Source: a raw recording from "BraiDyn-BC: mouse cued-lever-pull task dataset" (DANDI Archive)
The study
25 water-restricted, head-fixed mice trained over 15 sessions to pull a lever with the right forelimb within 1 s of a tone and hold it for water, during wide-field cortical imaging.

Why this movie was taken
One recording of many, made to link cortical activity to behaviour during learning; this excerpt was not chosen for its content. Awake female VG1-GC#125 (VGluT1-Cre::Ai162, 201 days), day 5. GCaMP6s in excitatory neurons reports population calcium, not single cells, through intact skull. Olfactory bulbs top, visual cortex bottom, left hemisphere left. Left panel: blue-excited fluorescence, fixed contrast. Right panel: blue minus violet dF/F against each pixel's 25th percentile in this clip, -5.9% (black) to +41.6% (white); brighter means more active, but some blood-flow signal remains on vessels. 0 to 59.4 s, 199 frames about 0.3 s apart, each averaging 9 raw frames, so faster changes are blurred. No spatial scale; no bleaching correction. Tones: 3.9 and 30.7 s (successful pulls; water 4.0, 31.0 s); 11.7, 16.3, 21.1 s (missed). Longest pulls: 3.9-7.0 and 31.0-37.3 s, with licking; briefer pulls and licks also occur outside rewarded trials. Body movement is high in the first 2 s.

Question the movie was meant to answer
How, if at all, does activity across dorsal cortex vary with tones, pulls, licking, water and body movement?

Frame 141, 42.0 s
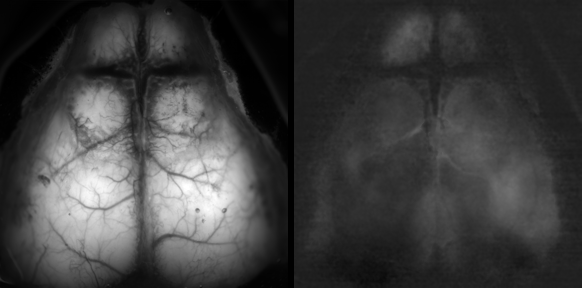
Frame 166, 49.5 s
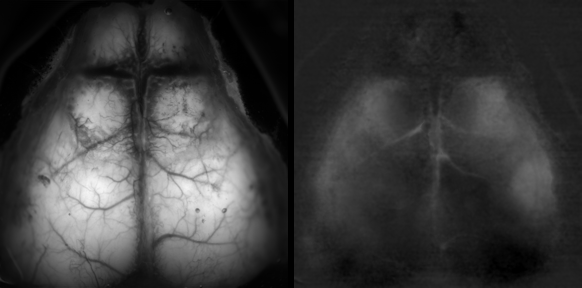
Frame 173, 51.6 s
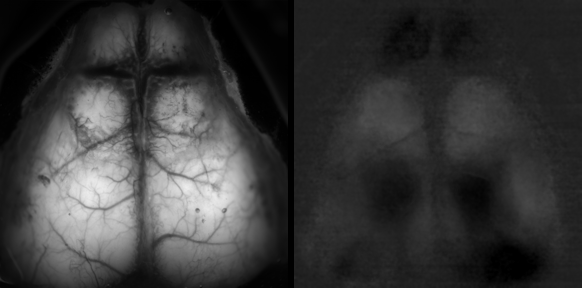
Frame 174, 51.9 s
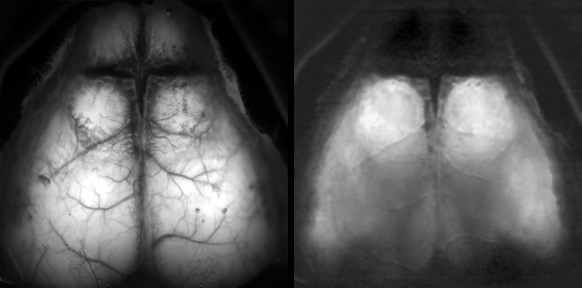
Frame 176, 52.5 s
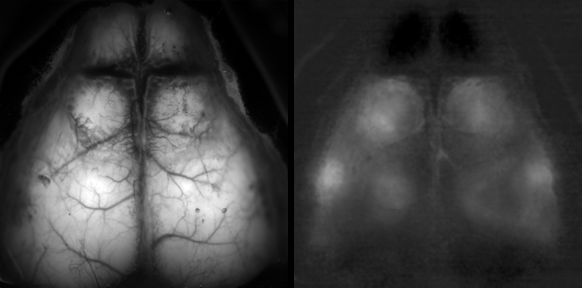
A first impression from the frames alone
A small one-sided far-lateral focus lights up just before a burst and matches the side the burst favours. Seen: at 39.0 s a compact left far-lateral patch is active while most of cortex is quiet, and the 39.3-39.6 s burst favours left frontal and far-lateral cortex. At 41.7 s a right lateral onset precedes a right-weighted spread at 42.0-42.3 s. At 49.2 s an isolated right lateral patch precedes the 49.5 s burst, which is strongest along that right margin. The notes treat these as separate whisker or face inputs; together they are three consecutive cases in which the side of the early focus matches the side of the burst. Inference: lateral whisker, face or secondary somatosensory cortex may seed or bias some self-initiated bursts, perhaps through an unrecorded one-sided whisker, face or postural movement 0.3 s before the lever moves. Three cases could be chance, and other large bursts (30.9, 58.5 s) show no such focus at this frame rate.

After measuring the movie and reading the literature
One-sided side-cortex spots do not set burst side
Small patches at the side of the mouse's cortex do brighten on one side before some large bursts of activity, but in six one-minute recordings from four mice their side matched the side the frontal cortex then favoured in only 10 of 21 cases, about chance.

The test against the claim comes first: focus side matched the later frontal side in 10 of 21 episodes in six movies. Three needed tests cannot be run: 30 Hz order, face video and the violet channel alone.

During quiet moments the cortex of this mouse shows small bright patches at the far side of one hemisphere, about where whisker, face or secondary somatosensory cortex should lie (inferred; no atlas was fitted). The first reader noticed three, left at 39.0 s, right at 41.7 s and right at 49.2 s, each followed by a burst said to favour the same side.

The patches are real: 3.5, 7.2 and 10.1 %dF/F in a frame against 2.1, 4.6 and 4.9 opposite, and present in uncorrected blue. The matching is weaker. The frontal cortex clearly follows the focus in 1 of 3. At 42.3 s parietal cortex favours the right but the front favours the left; at 49.5 s the frontal-lateral level is equal, and the right bias is mostly the patch persisting. The 51.9 s burst has a right lead and a left-favoured frontal-lateral response.

A fixed rule found one-sided foci in six of six movies. Of 118 burst onsets, early far-lateral change did not predict frontal side (rho -0.01), nor in 100 uncued ones (rho -0.03). A planted 0.3 SD dependence was detected; 0.2 SD was not. Foci were not special triggers: bursts followed 22 of 48 focus frames and 71 of 142 quiet frames with any global rise.

Evidence the other way: with the focus area cut out, the whole hemisphere matched in 26 of 35 strong cases, against 62% from shifted onsets (p 0.06); the correlation was 0.16 (p 0.08), 0.21 in raw blue (p 0.02), and weaker in uncued bursts (0.08). A weak same-hemisphere bias therefore remains open, as do persistence and spread light.

The ordinary reading is that bursts are mainly bilateral and far-lateral cortex is less mirrored: homotopic correlation is 0.82-0.95 there and 0.97-0.98 near the midline, and below frontal cortex in five of six movies. The nearest paper opened reports the same fall with distance from the midline (PMC6510533). Asymmetric and lateral-first motifs are described too (PMC12871110). Nothing new is established.

Could processing have made it? Averaging nine raw frames can turn a short lag into an apparent focus before a burst, and per-pixel baselines can shift left-right levels. Blue-violet subtraction alone did not make the foci, since raw blue shows them. The excerpts are one minute each, from four mice, with three sessions from one of them; the result goes no further than these.

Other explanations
1. Focus biases the burst toward its own hemisphere, weakly. For: case 1; 26/35 hemisphere-wide, p 0.06. Against: frontal 10/21 and 22/35; f173-174 in main; f71-72 in rec_16130809. About 20%; as a cause (seeding), about 5%.
2. One event caught by 0.3 s averaging, leading side first. Foci lead by only 1-2 frames. Part of the best explanation; needs the 30 Hz frames.
3. One-sided whisker, face or posture movement. Untested: no face or whisker signal here. Plausible for single foci (about 40%), compatible with the best explanation.
4. Blood-flow, motion or edge artefact. For: at f38 a one-sided far-lateral dark patch appears with moving edges (right edge strip 0.91 vs median 0.22). Strip values at f140 and f165, 0.37 and 0.42, are also above the median; 0.22 at f131. Only the right edge was measured. Against: compact bright foci present in raw blue. About 5%.
5. Right lead in this mouse. Strong pre-onsets: 14 right, 3 left in its three sessions; 7 right, 11 left in the other mice. Noticed afterwards; may be alignment or illumination.

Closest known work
PMC6510533 (2019, eLife), opened as passages, nearest: ongoing cortical activity is largely bilateral and left-right correlation falls with distance from the midline. Same: less mirrored far-lateral cortex. Differs: no test of focus side against burst side in the passages read; visual task.
PMC12871110 (Shank3 preprint), opened as passages: motifs around spontaneous forepaw movements include asymmetric ones and a lateral-to-medial somatosensory-motor wave. Differs: no prediction of burst side in the passages read.
PMC8253780, opened as passages: correlation between the two barrel cortices falls during whisking. Differs: mainly electrophysiology, no bursts or pulls.
PMC9671502, opened as passages: cortex-wide activity decodes self-initiated lever pulls; bilateral decoding in the passages read.
PMC6972923, PMC10774130: not opened.
Left as new: nothing established.

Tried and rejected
First ROI pass (midlines by mirror correlation, onsets from frontal cortex) missed the 42.0 s case: pooled n 88, rho -0.13 and -0.11; single-movie level-to-level r went both ways (main +0.51, p 0.18; rec_16130965 -0.60, p 0.03). Midlines were then set by hand and onsets taken from the dorsal mask; all three cases were then found.
ROIs and thresholds varied: correlation with burst level stayed -0.03 to 0.11, all non-significant. Correlations with burst increment were negative (frontal and frontal-lateral -0.10 to -0.27, several p<0.05); not interpreted, since pre-onset asymmetry enters both sides.
Isolated asymmetry steps >2 SD were followed by a burst in 14 of 43, above the all-frame base rate of 0.15-0.30; this excess disappears against quiet frames with rising signal, 22/48 vs 71/142.
The largest asymmetry step in main (f38) is a right-sided dark dip with moving edges, not a left focus, so it was not used as a counterexample.
Not possible here: violet channel alone, 30 Hz frames, face video.

